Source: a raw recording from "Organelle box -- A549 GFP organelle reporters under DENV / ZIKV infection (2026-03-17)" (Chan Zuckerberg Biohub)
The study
Live human lung adenocarcinoma cells (A549), each well carrying one GFP-tagged organelle marker, were imaged every 6 h on a spinning-disk confocal under four conditions: two uninfected replicate wells, one Dengue virus well and one Zika virus well.

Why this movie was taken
It is one field of many in a systematic collection of organelle reporters under infection, not chosen for what it shows. This field is from well D5, to which Zika virus was added. Left panel: GFP-tagged G3BP1, a marker for stress granules, in grey. Right panel: label-free phase, one plane, reconstructed from brightfield. There are 5 frames, at 0, 6, 12, 18 and 24 h after the first frame; filming began a few hours after virus was added, and the dose is not given. Scale 0.353 µm per pixel. No channel reports which cells are infected. GFP is a maximum projection that may not span the cells' whole depth, shown with gamma 0.7 and fixed contrast; the brightest parts can saturate. Bleaching, drift and focus are uncorrected. Cells can move, divide or detach unseen between frames.

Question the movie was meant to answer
Does the distribution or brightness of G3BP1, or the cells' number or appearance in phase, change over 24 h in a Zika-exposed well, and if so, when and in which cells?

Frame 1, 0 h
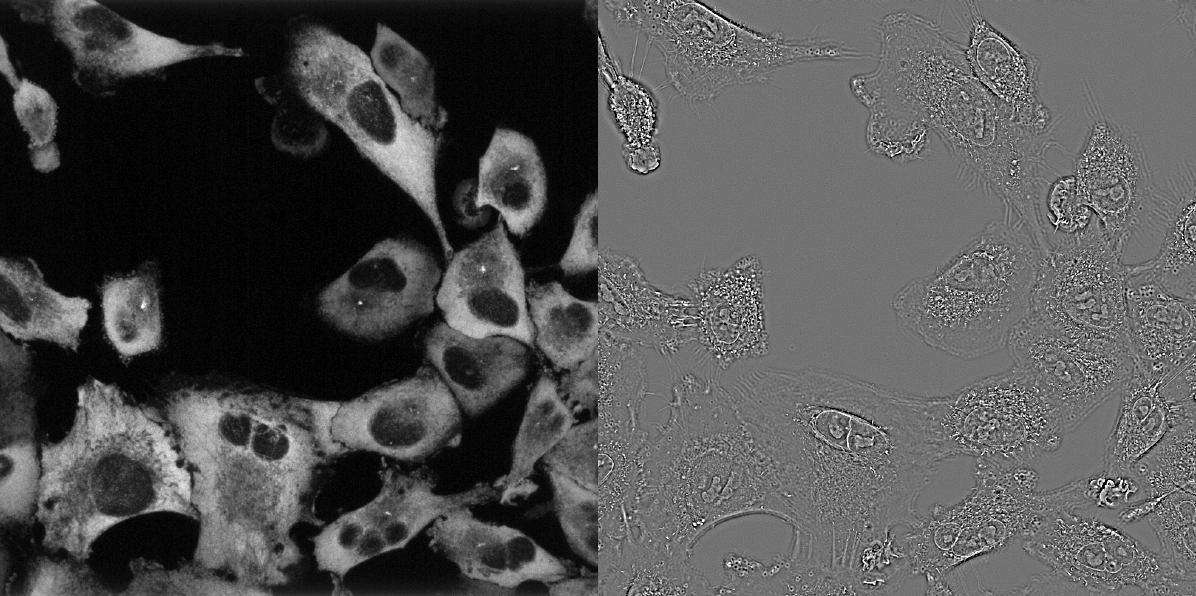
G3BP1 is spread through the cytosol of nearly every cell here, so the stress-granule machinery is mostly unassembled. G3BP1 is an RNA-binding protein. In other work, when stress kinases phosphorylate eIF2α and translation initiation stalls, mRNA released from polysomes lets G3BP1 condense with it into many cytoplasmic granules. Zika replicates on remodelled ER membranes, and its double-stranded RNA can activate one such kinase, PKR. In A549 cells double-stranded RNA can also activate RNase L, which destroys mRNA and yields smaller, rounder G3BP1 bodies instead of stress granules [PMC10830107]. Yet flaviviruses often suppress granules, and Zika can use G3BP1 to support replication [PMC6613768]. The experiment therefore asks whether these cells form granules, stay diffuse or begin to die.

The nuclei exclude most G3BP1 and appear as dark ovals, while mottled dim patches in the spread cells probably mark organelles that displace cytosol. Several cells carry one or two bright foci, including the small isolated cell in the close-up; uninfected wells show the same foci, so they belong to this reporter line rather than to infection. Expression differs between cells. The subconfluent population is mostly well spread, with a few small, rounded, dim cells or fragments that may be dying. One large cell has a divided or multilobed nucleus, probably an earlier division defect. Hours after exposure, none of this identifies infected cells.

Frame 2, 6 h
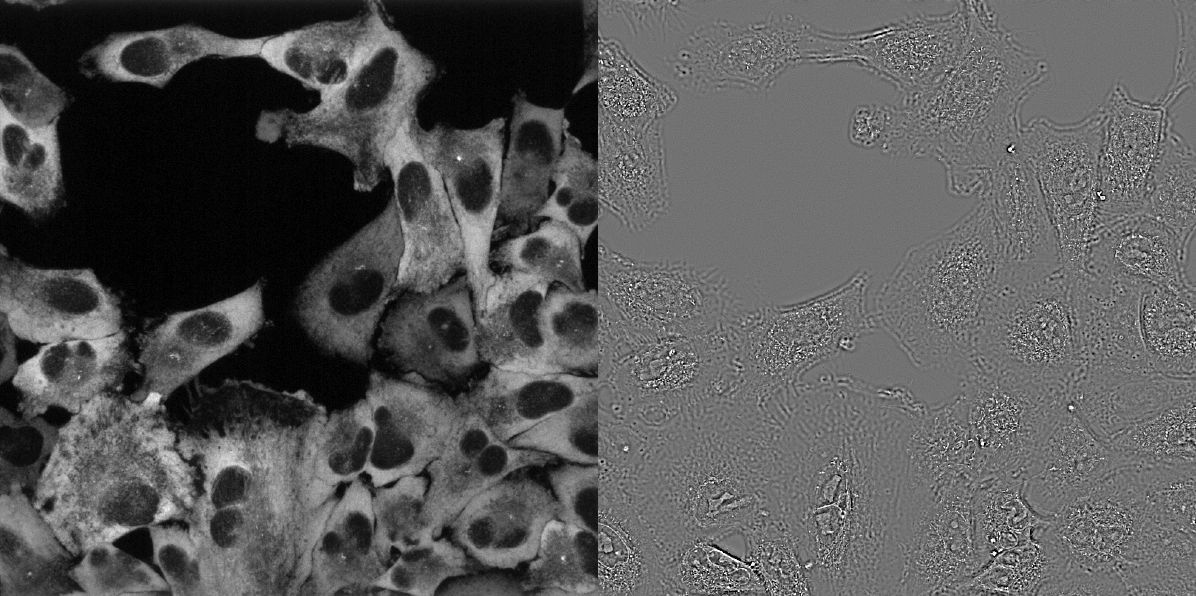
The cells keep G3BP1 dispersed in the cytosol while they spread, move and fill open ground, so there is still no sign of a population-wide stress-granule response. More cells now occupy the field, especially in the crowded region, through division, migration or both; six-hour gaps hide which. Most of the small rounded cells are no longer recognisable and may have spread, left or detached, so widespread death is not evident.

The large cell with the divided nucleus, which now looks binucleate, has a broad, thin lamella with a ruffled rim facing the gap. G3BP1 is faint there, probably because the sheet is thin and actin-rich, with little ribosome- and mRNA-containing cytosol. The isolated cell has probably become the elongated one nearby. Its focus now appears as a small irregular cluster beside the nucleus, favouring a reporter aggregate or organelle-associated signal over scattered stress granules. Infection could be absent, early or suppressing granules; these frames cannot distinguish them.

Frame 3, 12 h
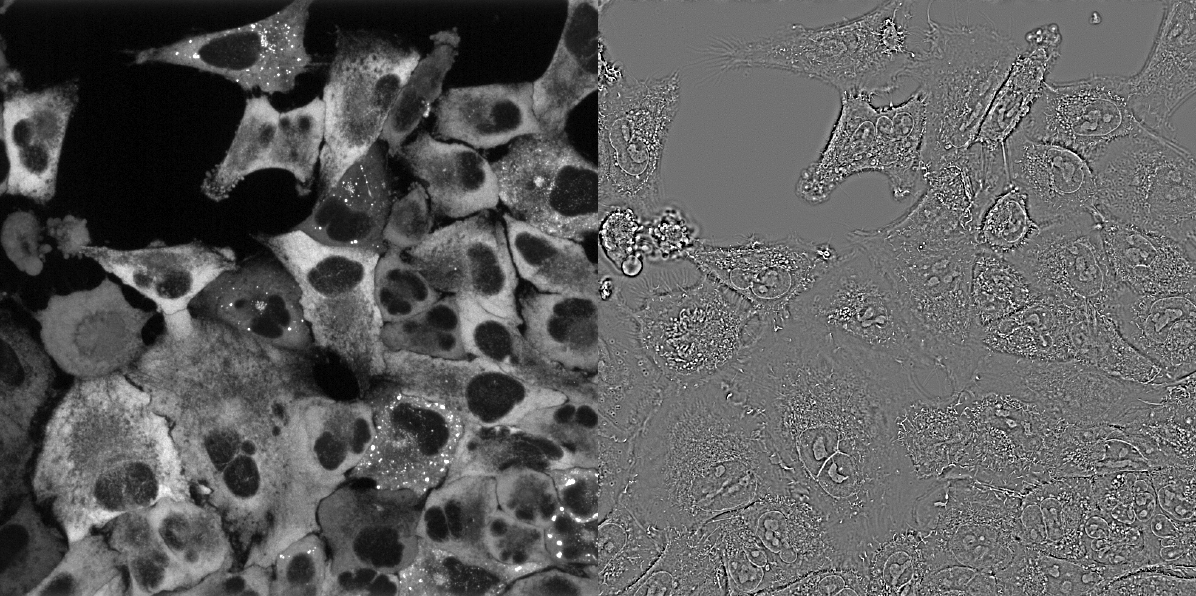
A minority of cells have now assembled G3BP1 into many cytoplasmic granules, the first granule response in this field. About eight cells carry bright puncta, among them a stretched cell at the gap edge and one in the crowded region with puncta all around its nucleus, while most neighbours stay diffuse. That cell-by-cell pattern argues against a stress shared by the whole well and fits uneven infection. Viral double-stranded RNA could act through PKR to make stress granules, or through RNase L to make the small round bodies known from A549 cells [PMC10830107]; G3BP1 alone cannot tell them apart. Other stress in individual cells remains possible, since infection is unmarked.

In two cells by the gap, the cytosol is dim between puncta, but the cells that probably became them were already about as dim at 0 and 6 h. They are therefore probably low expressers, rather than cells whose cytosol has been emptied into granules. Each also has a compact cluster beside its indented nucleus, resembling the 6 h clusters and probably distinct from the scattered granules.

The remaining cells have largely closed the lower gap. One rounded cell no longer excludes G3BP1 from its centre, probably because its nuclear envelope has opened for mitosis. A few blebbed, rounded cells at the gap edge are probably dying, without obvious granules.

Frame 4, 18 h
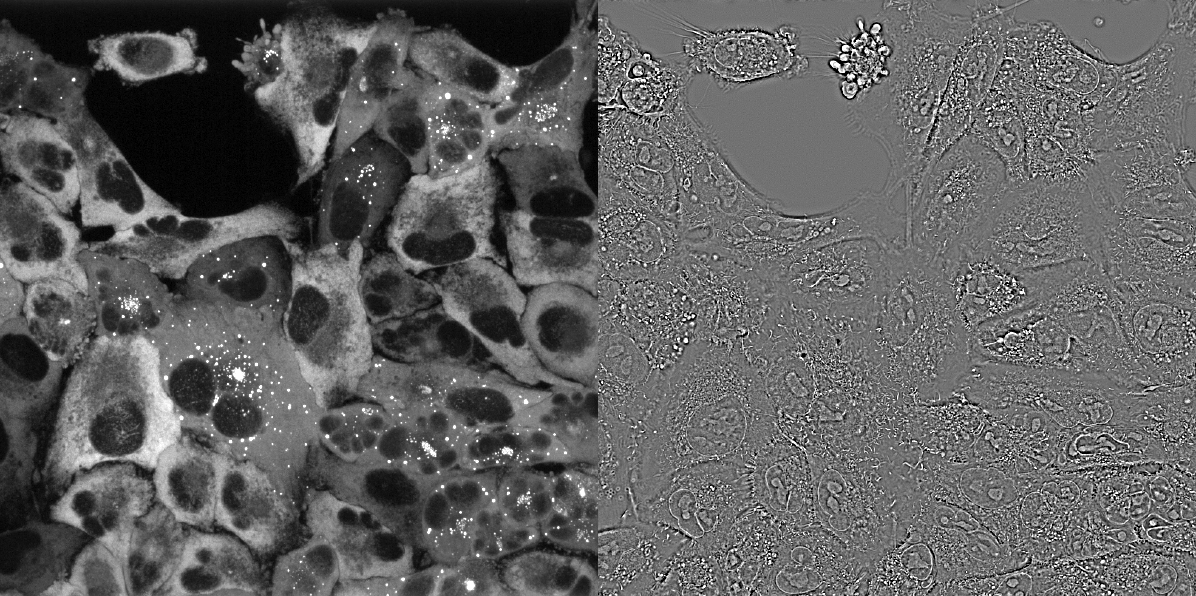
G3BP1 granule assembly is spreading to more cells, and bright puncta have roughly tripled across the field, though many neighbours remain diffuse. The large binucleate cell makes the clearest switch: its mottled, diffuse G3BP1 has become smooth cytosol with many puncta. Between them the signal is no dimmer than at 12 h, so these granules hold too little of the reporter to drain the cytosol measurably, or a change in cell thickness hides the loss. The lost mottling suggests that organelles or cell shape rearranged too. Its granules thicken toward a bright cluster beside the nuclei, probably because microtubule transport gathers them near the centrosome. This weakens my earlier view that such clusters are distinct from the scattered granules; some may be one continuous population.

The two granulated cells beside the gap still carry puncta, so their response either persists or has re-formed. Delayed, cell-by-cell onset fits infections reaching an RNA-sensing or translation-blocking stage at different times, although infection remains unmarked.

A granulated, multilobed cell now lies near the former rounded cell's position; it may be that cell after failed division, or a migrant. One violently blebbing cell with puncta is probably dying. It sits where a stretched, granulated cell lay at 12 h and may be that cell, in which case death followed granule assembly within six hours.

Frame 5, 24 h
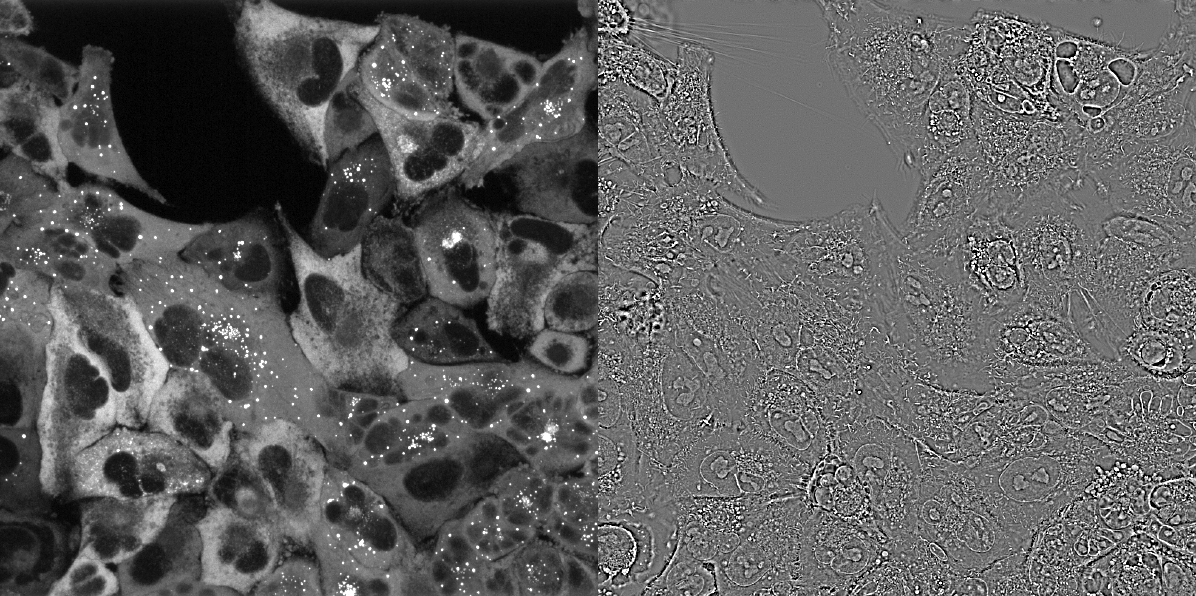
G3BP1 granules persist and keep appearing in new cells, while many neighbours remain diffuse. The binucleate cell still carries its granules after six hours, and its dense juxtanuclear cluster has loosened into separate puncta, supporting one continuous population. Below it, a cell with a lobed nucleus now has many tiny puncta in bright cytosol. This probably captures early assembly, before small condensates fuse or coarsen into the fewer, larger granules seen elsewhere. Cells bordering the gap on the left also now show puncta in smooth cytosol.

The violently blebbing cell is gone, probably detached. The isolated oval cell near it has also left its place, and long retraction fibres cross that space to a cell at the field edge, so it probably migrated. Most cells stay attached. In the upper right, one cell has large, sharply outlined compartments that exclude G3BP1, probably vacuoles; Zika causes ER-derived swelling of this kind in other cells [PMC6971992].

Delayed, uneven spread of this response fits progressing infection. Uninfected wells filmed alongside stay almost free of granulated cells, so virus exposure is the likely cause, but an infection marker is needed to show that the granulated cells are the infected ones.

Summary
G3BP1 binds RNA and normally stays dispersed in the cytosol. In other work, when translation initiation stalls, it condenses with released mRNA into stress granules, and viral double-stranded RNA can trigger this through PKR. In A549 cells double-stranded RNA can instead activate RNase L, giving smaller, rounder G3BP1 bodies [PMC10830107]. At 0 and 6 h nearly all cells kept G3BP1 diffuse, apart from one or a few foci also seen in uninfected wells, while they spread and filled open ground. By 12 h a minority held many granules. By 18 h more cells had joined, including the large binucleate cell, whose mottled cytosol became smooth but no dimmer. At 24 h it still carried granules, its dense cluster beside the nuclei had loosened, and further cells had puncta, while many neighbours stayed diffuse. Assembly was therefore asynchronous and was seen in that cell in two frames 6 h apart, though cycling between frames would be missed. A few cells blebbed, and one granulated cell disappeared, but most stayed attached. Infection reaching an RNA-sensing or translation-blocking stage at different times probably explains this, but neither infection nor translation was measured.

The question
The movie answers partly. G3BP1 distribution clearly changes: it is mostly diffuse at 0 and 6 h, granular in a minority of cells at 12 h, and granular in more cells at 18 and 24 h. Bright puncta number about 5, 3, 100, 310 and 390 in the successive frames. Typical cytosolic brightness changes by only about a tenth, and dim granulated cells by the gap were probably dim before; total reporter per cell cannot be judged, since granules saturate. Cells cover about 54% of the field at first and 87% at the end, without widespread loss; uninfected fields fill in too. Phase shows isolated blebbing cells at 12 and 18 h and large compartments in one cell at 24 h. Three uninfected fields from two wells keep baseline foci, with one obviously granulated cell, at 18 h. A second field of the Zika well repeats the 12 h onset, and one Dengue field shows granules from 18 h. Virus exposure is therefore the likely cause, but with one well per virus and no infection marker, the granulated cells cannot be equated with infected ones.

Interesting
1. Granulated cells tend to adjoin one another at 18 and 24 h, and several nuclei seem to share smooth, evenly bright cytosol around the binucleate cell and in the crowded region. This could reflect local viral spread or cell fusion; thin overlapping cells could look similar. Confidence is moderate for clustering and low for fusion. Test with viral envelope staining, a membrane marker and mixed differently labelled cells.

2. Granules may be PKR-driven stress granules or RNase L bodies, and bright, mottled cells stay granule-free beside granulated ones, notably next to the binucleate cell. Those may be uninfected, at an earlier stage or suppressing granules. Confidence in the contrast is high, in granule type and cause low. Test with double-stranded RNA staining, puromycin labelling of translation, and PKR and RNase L knockouts.

3. Multilobed or multiple nuclei are common from 0 h and equally obvious in uninfected wells, so Zika is not needed to make them; the reporter line may divide abnormally. Confidence is high that they are independent of infection, low on origin. Compare parental A549 cells, filming nuclei every few minutes.

